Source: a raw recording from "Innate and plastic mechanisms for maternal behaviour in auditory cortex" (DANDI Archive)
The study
The authors image calcium in excitatory or inhibitory neurons of the auditory cortex of female mice while playing tones, pup distress calls and altered calls. They ask how much of the cortex's sensitivity to pup calls is innate, and how experience with pups and oxytocin shape it.

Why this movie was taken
It is one of many recordings made to follow responses before and during co-housing with a mother and litter. This virgin female (C57BL/6) was tested for retrieval every 12 h and imaged when she had just begun to retrieve pups. Pitch-shifted versions of a pup call were played (the label suggests call 71b shifted by 3, 6 and 9 semitones); sound times are not stored. In vivo two-photon imaging, one grey panel: a calcium indicator (not named) in inhibitory neurons, brighter when calcium rises with firing. The clip is raw frames 413-646 of 980, at about 3.9 frames per s, 0 to 59.14 s. Running mean of 3 frames (0.8 s), so fast changes are blurred; light smoothing, fixed contrast, photon noise remains. Motion and bleaching are not corrected. Scale and orientation unknown. Not selected for content; may be uneventful.

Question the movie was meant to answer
Do inhibitory neurons in the auditory cortex change their calcium signal while pitch-shifted pup calls are played, and if so which cells and when?

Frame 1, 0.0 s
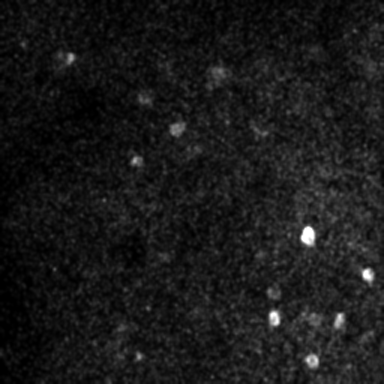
The labelled cells are inhibitory neurons in the auditory cortex of an awake-or-anaesthetised state we are not told, scattered singly among excitatory neurons that carry no label here. That sparseness fits cortex generally, where GABAergic cells are roughly a fifth or less of neurons. Sound-driven input from thalamus and neighbouring pyramidal cells makes them spike, calcium enters through voltage-gated channels, and the indicator brightens within fractions of a second, then fades over about a second or more as calcium is pumped out. Their GABA release shapes how strongly, and how selectively, excitatory cells answer a call. The experiment asks whether shifting a pup call's pitch changes that inhibitory drive in a virgin who has just begun retrieving.

At this moment roughly a dozen somata stand above the dim neuropil, which here is the mesh of dendrites and axons of inhibitory cells. One soma is far brighter than the rest; it may be firing or may simply hold much indicator, and because much of it is saturated we cannot tell whether its nucleus is dark. Several neighbours show a bright rim around a darker centre, as expected when indicator stays in the cytoplasm and out of the nucleus. Others are barely visible, probably quiet, weakly expressing or partly out of focus. One frame cannot separate resting brightness from activity; only changes within each cell can.

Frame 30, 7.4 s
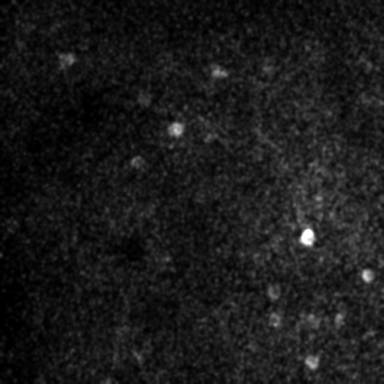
Several of the inhibitory neurons are losing calcium, each at its own pace, probably because firing that began before the clip is tapering off. In the cluster below the brightest cell, one rim-bright soma was strongly lit at the start. It roughly halves in about 2 s and stays low, leaving a faint ring. Its partner across the cluster fluctuates but holds its signal until about 3.6 s, then dims, while the cell at the field edge drops clearly only from about 7 s.

A decay lasting seconds outlasts the indicator's usual fall after a brief burst, so spiking probably dwindled rather than stopped at once. The weak cell just above the first fader and a soma farther away barely change, which argues against bleaching or a uniform focus shift. The brightest cell is saturated, hiding modest changes.

By 7.2 to 7.4 s the neuropil starts to brighten, as the field-edge cell falls. Sound times are not stored, but in other recordings from this mouse and another, surges of neuropil calcium start on one fixed grid of about 10.2 s, probably the playback schedule. That grid would place a call at about 6.7 s here, so the edge cell's drop could be a call response, suppression for instance, or coincidence.

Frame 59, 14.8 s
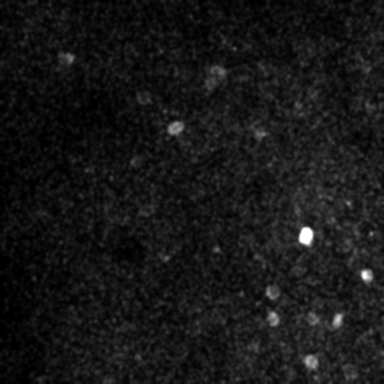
Inhibitory neurons and their neurites take up calcium in two waves, the first probably answering a call. The neuropil rises about 40% to a peak at 7.9 to 8.2 s, just over a second after the likely call time, and is back down by 9 s. The distant ring-like soma brightens with it. A dim remote soma nearly doubles by 8.2 s and fades over the next 2 s, and its small neighbour also brightens by about 8.4 s, stays variably bright until about 12.5 s and has nearly vanished by 14.8 s. The three cells of the cluster's row do not join this wave strongly.

The second wave comes mid-interval, where no call is expected, so it is probably spontaneous. The cluster partner brightens from 12 s and peaks near 13.6 s, when the field-edge cell doubles and the saturated brightest neuron also climbs. The first fader joins late, rising by about half until 14.6 s, while the ring above it changes little. This recovery is further evidence against bleaching as the cause of the earlier dimming. Neuropil rises modestly again and the tissue shifts slightly in the plane, so arousal or a small body movement may have accompanied the bout; focus may add to changes in the faintest cells.

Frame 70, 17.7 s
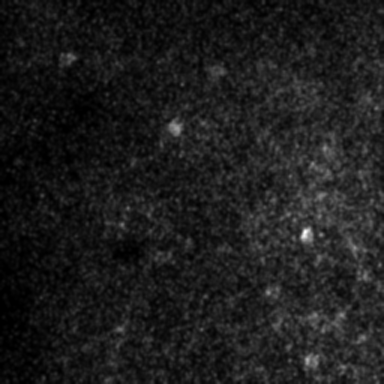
Calcium is falling in the brightest inhibitory neuron, the cluster partner, the field-edge cell and the first fader, probably as their shared bout subsides. The partner and edge cell have lost most of their gain by about 15.9 s. The brightest soma drops below saturation, fading quickly until about 16.4 s and then more slowly. By 16.6 s its rim outshines its centre, which suggests the nucleus excludes indicator and that strong firing explained much of its filled look. One small remote soma nearly vanishes meanwhile, so a slight drift in depth may add to the decline, but the ring above the first fader, the soma below the cluster and the distant ring-like soma hold steady.

From about 17.4 s a new wave begins: by 17.7 s the neuropil has brightened by about 60%, a thin process, probably a neurite, appears near the field-edge cell, and the paler cluster somata lose contrast against the glow. This starts within about half a second of the next time on the 10.2 s grid (16.9 s), so it is probably a call-evoked calcium rise in the dendrites and axons of inhibitory neurons. Somata that lose contrast have not lost their own brightness to match, which argues against the tissue simply leaving the focal plane.

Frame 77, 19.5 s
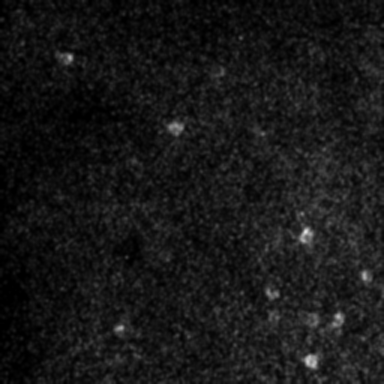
The inhibitory network gives a strong, brief response, probably to a call. Neuropil calcium roughly doubles by 18.2 to 18.4 s, about 1.3 s after the likely onset, and is almost back to rest by 19.5 s. Thin neurites light up within it, as expected if many dendrites and axons of inhibitory cells are active at once. In visual cortex, too, neuropil answers a stimulus more reliably than nearby somata [PMC5519560].

Some cells respond clearly. A small remote body that was almost invisible rises more than fourfold by 18.4 s and a process brightens with it, so calcium probably fills the soma and its dendrite together. A soma below the cluster nearly doubles at 18.4 to 18.7 s, and a small three-cornered soma brightens by about half. The cluster somata look erased, but mainly because the glow around them rises to nearly their own brightness.

The formerly brightest neuron keeps declining slightly and stays a rim around a darker centre; the field-edge cell recovers from 19.2 s. Vessel shadows stay in place and dark, and the tissue hardly shifts in the plane. A small depth movement cannot be excluded, since sounds can trigger subtle whole-body twitches in mice [PMC13326863], but it is not needed to explain the main change.

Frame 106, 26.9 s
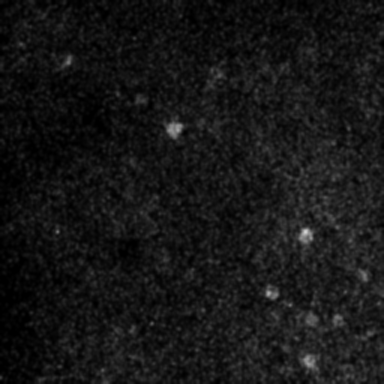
The formerly brightest inhibitory neuron and the field-edge cell gain calcium together, probably in a new bout of firing. Both are brightest around 22.0 s and then decline: the first drops by 24.3 s to a moderate level and holds there, while the field-edge cell is still bright at 23.0 s but faint by 25.6 s. The neuropil stays at rest and other somata keep their places without brightening with them, so this is activity particular to these cells. The peak comes about 5 s after the last likely call, too late to be its direct response, so spontaneous firing is likelier.

The cluster partner does the opposite, fading between 19.5 and 20.7 s and staying low. It rose with the field-edge cell earlier but not now, which weakens the idea that those two simply share one input.

The cell above the first fader becomes a fuller, slightly brighter ring by 25.6 s, perhaps from slow refocusing or modest calcium entry. The small remote body that responded with its process decays smoothly to near its resting level by about 22 s, as calcium is cleared, and the soma below the cluster settles likewise.

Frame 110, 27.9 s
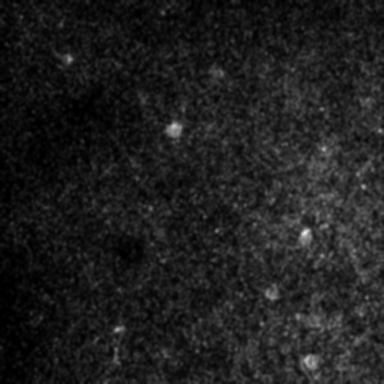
A second strong wave of calcium begins across the inhibitory neurites, probably in answer to the next call. The grid places a call at about 27.1 s, and the neuropil starts to brighten at about 27.4 s and is clearly raised by 27.7 to 27.9 s. Fine puncta and thin neurites stand out in it, while the paired cluster somata and the field-edge cell lose contrast against the rising glow rather than dimming themselves.

The small remote body lights up again by 27.7 s, and a fine process appears with it. It was the clearest responder ten seconds earlier, so repeated recruitment at the same point of the cycle makes a call response likelier than chance firing. The distant ring-like soma brightens slightly.

The formerly brightest neuron does not join: its signal stays level, though its cap stands out more. Since that cell is not the source of the surge, the wave must come from the processes of many others, some with somata outside this plane. Arousal or a small twitch could accompany a sound and add to it, and a slight depth change could alter the cap.

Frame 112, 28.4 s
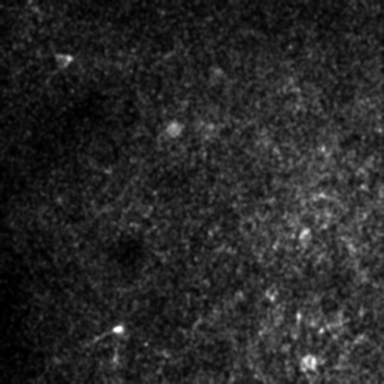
The inhibitory response is near its height, with neuropil calcium about twice its resting level just over a second after the likely call. Compact puncta and thin neurites brighten in the cluster, where the paired somata are now hard to pick out, probably dendrites or axons of labelled cells filling with calcium. One neurite near the field-edge cell lies where a thin process lit up in the previous wave, so the same branches seem to be recruited again.

The small remote body rises more than fivefold by 28.2 s, and a second, oblique process joins the first by 28.4 s: calcium is spreading through, or becoming detectable in, several of its dendrites. The three-cornered soma brightens by more than half and shows a faint process. The soma below the cluster climbs steeply too, well above its surroundings, and has now responded in two successive waves.

The formerly brightest neuron keeps its signal within a few per cent but loses contrast as the neuropil rises around it. Selective brightening with fixed vessel shadows favours activity over refocusing, though a small accompanying depth change could sharpen some processes.

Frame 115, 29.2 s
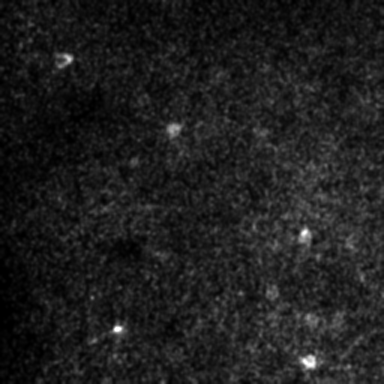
The inhibitory wave has passed its peak and calcium is being cleared from the neurites. Neuropil and the thin processes crossing the cluster hold until about 28.7 s, weaken at 28.9 s and have lost over half of their gain by 29.2 s. Rounded cell bodies stand out again mainly because the glow around them is fading.

The strongest responders fall more slowly than the neuropil. The soma below the cluster peaks at 28.7 to 28.9 s at about double its earlier level and is still bright at 29.2 s, as a compact body with a darker, probably nuclear, centre. The small remote body also stays bright while its processes fade; a soma clears calcium more slowly than a thin dendrite because it has less membrane for its volume. The three-cornered soma is still raised and now shows an open rim.

The formerly brightest neuron, level through the wave, starts to gain signal by 29.2 s, chiefly at its cap. A response delayed by about 2 s is possible, but the change is still small.

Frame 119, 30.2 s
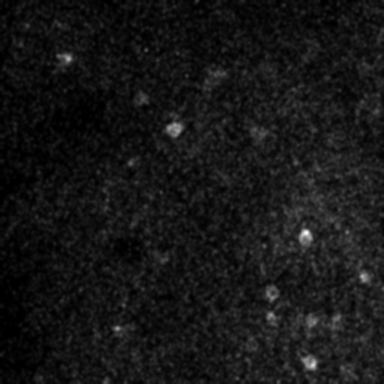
As neuropil calcium returns to rest, a second set of inhibitory neurons brightens, later than the first. The formerly brightest neuron peaks around 29.7 s, about a third above its level during the wave, and dims by 30.2 s. The field-edge cell emerges from 29.4 s and gains about half by 30.2 s, and the first fader rises a little near 29.7 s. These gains come 2 to 3 s after the likely call, while the surrounding glow is falling, so neuropil light cannot account for them. Delayed or rebound firing after the call is plausible; a modest spontaneous bout or a slight change of depth would also fit.

The early responders decay. The small remote body fades toward rest, the three-cornered soma shrinks to a faint cap, and the soma below the cluster falls back most of the way. The ring above the first fader shows a dark, probably nuclear, centre by 30.0 s now that the glow has cleared. Early and late cells may therefore play different parts in the response.

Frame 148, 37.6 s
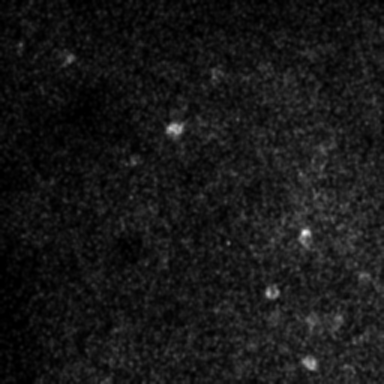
Between waves the inhibitory neurons follow separate courses while the neuropil stays near rest, so changes here can be read cell by cell. The field-edge cell loses most of its brief gain by about 32 s and ends as a faint cap, probably because the firing that lit it has passed. The first fader dims more slowly and is barely detectable by 36.4 s. The soma below the cluster brightens again by about a quarter near 31.2 to 31.7 s, with no wave around it, so it also fires outside the likely call times.

The formerly brightest neuron dims by 32.8 s, stays low at 33.8 s and recovers by 35.1 s, perhaps a pause and resumption of firing. Its cap ends bright over a narrower, dimmer body, however, so a change of depth may contribute. The cell above the first fader is weak at 32.8 s, fluctuates, and is a clear, brighter ring by 37.6 s. Modest calcium entry is plausible because its immediate neighbour fades meanwhile, but slow drift could favour one soma over another. The last frames reach the next likely call time, about 37.4 s, and the neuropil is only just beginning to lift.

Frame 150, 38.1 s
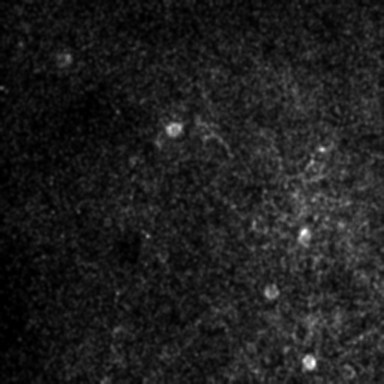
A further wave of inhibitory calcium starts, again on the beat of the likely playback schedule. The neuropil brightens by about 60% between 37.4 and 38.1 s, and the field-edge cell and paired cluster somata lose contrast in it without dimming much. A curved neurite lights up beside the distant ring-like soma and a punctum with branching processes above the formerly brightest neuron. The soma below the cluster rises by about half, its third such response.

The pattern is not a copy of the previous two. The curved neurite was not prominent in them, and the small remote body, so strong then, is only beginning a weak rise. Different calls, such as different pitches, could recruit different branches, but a small change of depth or ordinary trial-to-trial variation could do the same.

The timing is informative: waves have now begun near 7, 17, 27 and 37 s. Such regularity, shared with other recordings of this mouse and another animal, weakens the idea of spontaneous arousal and favours a timed sound. Two other mice in the set lack the clear rhythm, so it is not simply the imaging cycle.

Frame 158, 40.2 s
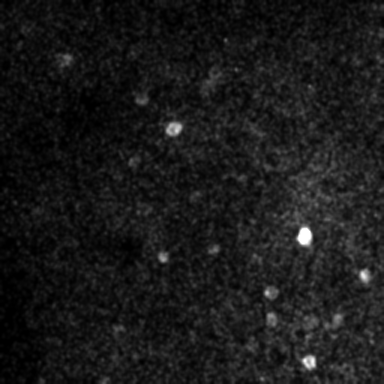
The brightest inhibitory neuron undergoes a strong calcium rise just after the wave begins, probably a vigorous bout of firing. It climbs from 38.1 s, about 0.8 s after the likely call, is saturated across most of its soma by 39.2 to 39.4 s and stays so through 40.2 s. A thin process, probably its dendrite, shows at its upper pole around 39.4 s, then fades while the soma stays bright.

Neuropil light cannot explain this: the neuropil peaks at about 38.4 s and falls while the soma keeps rising. The ring above the first fader brightens earlier, to about half above its level before the call at 38.7 s, then fades. Several cells come later: the field-edge cell more than doubles by 39.9 s, the first fader doubles, and two dim remote somata rise at 39.4 to 39.9 s. That order, with the neuropil, ring and soma below the cluster first and a second group a second later, echoes the previous wave but is stronger.

A call could drive it, and differing pitch might explain why this neuron answered weakly before, but its spontaneous bouts keep chance coincidence open. The small remote body responds only weakly this time.

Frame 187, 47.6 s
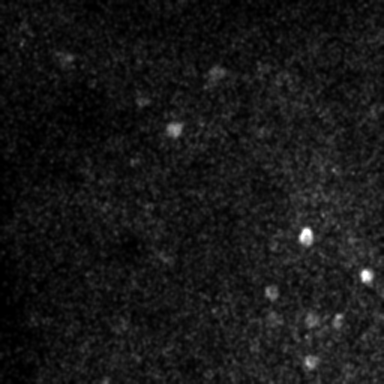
The two most active inhibitory neurons lose calcium together and then gain it again, probably as one bout of firing ends and another begins. The brightest cell falls from saturation by 41.5 s and is a dim rim-bright soma around 44.0 to 44.8 s. The field-edge cell dims alongside it and nearly vanishes at 44.0 s. Both climb steeply from about 45.1 s and stay bright at 47.6 s, with the field-edge cell now near saturation. The cluster partner joins more weakly, peaking around 46.3 s, and the ring above the first fader rises by about a third to half at the same time, so the bout spreads beyond the pair.

The neuropil barely changes, the somata keep their places and no wave of neurites appears, so activity explains this cycle well. Two dim remote somata that joined the last wave fade to rest by 42.8 s, as expected when calcium is cleared.

The new rise starts nearly 8 s after the last likely call and more than 2 s before the next, whereas the shared peak near 22.0 s came about 5 s after one. It is therefore probably spontaneous, and these two cells appear to share an ongoing input beside any response to calls.

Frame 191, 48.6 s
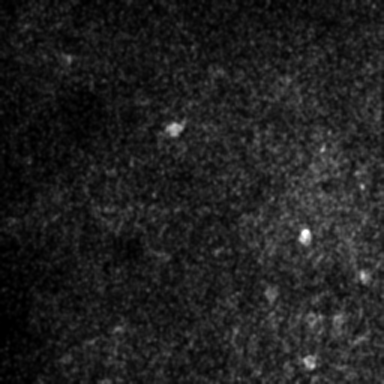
A new wave of inhibitory calcium begins on schedule, one grid step after the last. The likely call falls at 47.6 s; the neuropil starts to lift at 47.9 to 48.1 s and is up by about 60% at 48.6 s. Neurite-like puncta emerge above the brightest neuron, the soma below the cluster begins a modest rise, and the small remote body starts to brighten. This onset was predictable, which strengthens the case for a sound-evoked response.

The two active neurons move the other way. The field-edge cell loses nearly half of its signal between 47.6 and 48.6 s, and the brightest neuron falls slightly and changes from a bright ring to a cap over a dimmer body. Their bout began about 2.5 s before the likely call, so the call did not start it. The edge cell also fell from a bright state just after the likely call near 6.7 s, so calls may suppress it, perhaps through inhibition from other interneurons. A bout ending by chance, or a slight depth shift, would look similar.

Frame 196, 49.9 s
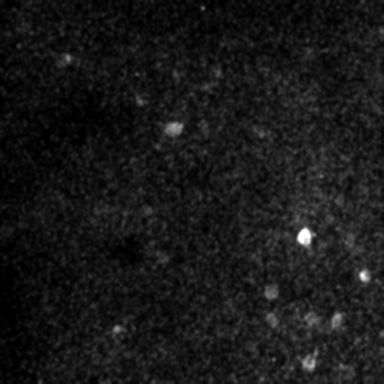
The inhibitory wave peaks and recedes, and the brightest neuron takes on more calcium on its falling side. Neuropil calcium is highest at 48.9 to 49.2 s, about two thirds above rest, and is nearly back by 49.9 s. The brightest soma dips at 48.9 s, then climbs from 49.2 s and is largely saturated by 49.7 s. It rises while the glow around it fades and exceeds its bright-ring state at 47.6 s, so renewed firing is probable. The rise again begins 1 to 2 s after the likely call, as in the previous wave, which favours a delayed response, although this cell was already in a bout.

The field-edge cell pauses near 48.9 s and regains part of its signal by 49.9 s. The small remote body with its process is brightest around 49.2 s, nearly four times its resting level, and then fades. The soma below the cluster brightens by about two thirds to 49.4 s and settles quickly, so both early responders answer this wave too. Cluster somata stand out again as the neuropil dims.

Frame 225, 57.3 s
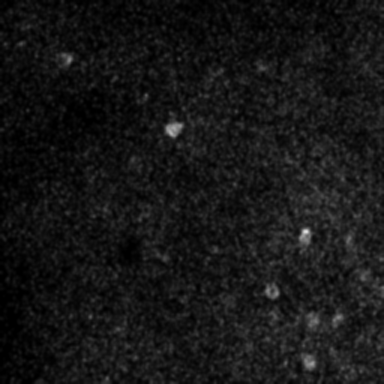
The two most active inhibitory neurons lose their calcium again, probably because the bout around the last wave has ended, while the first fader has a brief bout of its own. The field-edge cell drops first, to a moderate ring by 51.2 s, and is only a faint trace by 57.3 s. The brightest neuron is still partly saturated at 51.2 s, is modest by 52.5 s and stays low. With somata holding their places and the neuropil at rest, falling calcium explains the decline.

The first fader nearly doubles between 49.9 and 50.7 s and is back down by about 52 s, and a small remote soma rises alongside it to a peak near 50.9 s. Both peak about 3 s after the likely call, with no glow around them, so this may be a late response or a separate spontaneous event.

Unlike the previous cycle, no rebound of the bright pair follows 7 to 8 s after the wave, so such bouts do not recur reliably. The first fader fades further from 52.5 s and nearly disappears by 56.1 s, while the ring above it fluctuates without a lasting trend. A cap forms on the brightest neuron by 57.3 s, so slow drift in depth may shape these faint late changes.

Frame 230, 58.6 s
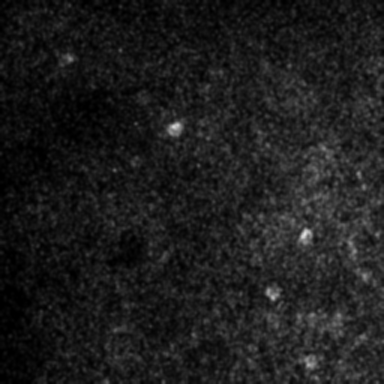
Another wave of inhibitory calcium starts on the 10.2 s schedule, whose next likely call falls at 57.9 s. The neuropil is at rest until 57.9 s, lifts at 58.1 to 58.4 s and is up by about half at 58.6 s. Puncta and short neurite-like segments appear near the field edge by 58.4 s, where neurites lit up in earlier waves, and the paired cluster somata blur into the brightening mesh. The onset further supports a sound-evoked response.

The rise is strongest around and above the brightest neuron and in the cluster, and much weaker on the opposite side of the field. Uneven labelling or depth of the tissue may set that pattern, since resting brightness is uneven in the same way, but a patch of cortex more strongly driven by these calls is possible.

The ring above the first fader gains about a quarter and loses its dark centre. The brightest neuron rises only slightly beneath its cap, within what the glow could add. The soma below the cluster and the small remote body have barely begun, as expected this soon after a call.

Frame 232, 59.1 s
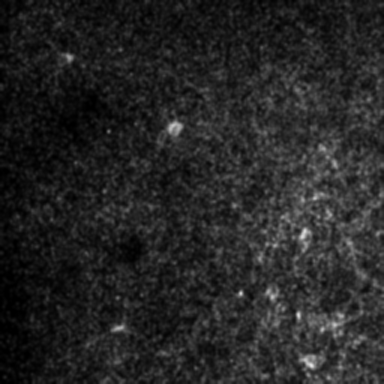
The inhibitory response builds quickly: by 59.1 s neuropil calcium is about twice its resting level, some 1.3 s after the likely call. Neurites brighten near the field edge and compact puncta around the cluster, probably dendrites or axons filling with calcium, and the paired cluster somata gain signal within the glow.

The same early responders as before join in. The small remote body more than doubles within half a second and elongates as its oblique process lights up. The soma below the cluster, flat until 58.9 s, rises by about 40% by 59.1 s, and the three-cornered soma brightens too. Their return at the same delay makes them the best candidates for call-responsive cells. A slight depth shift could still add to the altered outlines, for example the dimmer cap and narrow tail of the brightest neuron.

The brightest neuron shows no rise yet. Its strong rises in the two previous waves developed 1 to 2 s after the likely call, and the clip ends before that, leaving a repeat untested.

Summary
Inhibitory neurons of the auditory cortex take up calcium when they spike, and the GABA they release shapes how excitatory cells answer sound. Here two kinds of activity overlap. About every 10.2 s a wave of calcium spreads through the neuropil, the dendrites and axons of inhibitory cells. It peaks near 7.9, 18.4, 28.7, 38.4 and 49.1 s and is rising again when the clip ends. Each lasts about 2 s and lifts the neuropil by 40 to 110%. Neurites light up, pale somata lose contrast in the glow, and a few somata respond: the soma below the cluster and the small remote body in every wave but the first.

Between and across waves, some cells fire in bouts lasting seconds. The brightest neuron started saturated, fell by 16.6 s, peaked near 22.0 s, saturated at 39.2–40.2 s and again near 49.7 s, and was modest by 52.5 s. The field-edge cell often rose with it (13.6, 22.0, 39.9, 46.3 s).

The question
Probably yes. Sound times are not stored, but the waves start within about half a second of a fixed grid (6.7, 16.9, 27.1, 37.4, 47.6, 57.9 s) shared by other recordings from this mouse and another animal, which is almost certainly the playback schedule. The neuropil, soma below the cluster, small remote body and three-cornered soma respond first, peaking 1 to 2 s after the likely call. The brightest neuron, field-edge cell and first fader follow in some waves, notably at 39–40 s. Several large bouts (13.6, 22.0, 46 s) do not fit the grid and are probably spontaneous. Vessel shadows hold still and somata do not darken together, so a large focal shift is unlikely, but a small one is not excluded. Which pitch played when is unknown, so nothing here reveals pitch preference.

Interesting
1. Waves differ in make-up. Those near 18, 29, 49 and 59 s share neurites and the small remote body; the one near 38 s lights a curved neurite and only weakly that cell. Different pitches may recruit different branches and cells, but depth changes or trial variability could too. I am fairly confident of the difference, not its cause. Aligning trials with the stimulus list would test it.

2. The brightest and field-edge cells often rise and fall together outside the likely call times, and the field-edge cell twice dropped from a bright state just after one (7 and 48 s). Shared input, or a call that suppresses it, would fit, but two cases are few. Averaging all trials and staining for parvalbumin or somatostatin would help.

3. Sounds can trigger subtle body twitches in mice [PMC13326863], so part of each wave could reflect arousal or movement rather than hearing. Face video, silent trials and a calcium-insensitive second fluorophore would separate these.

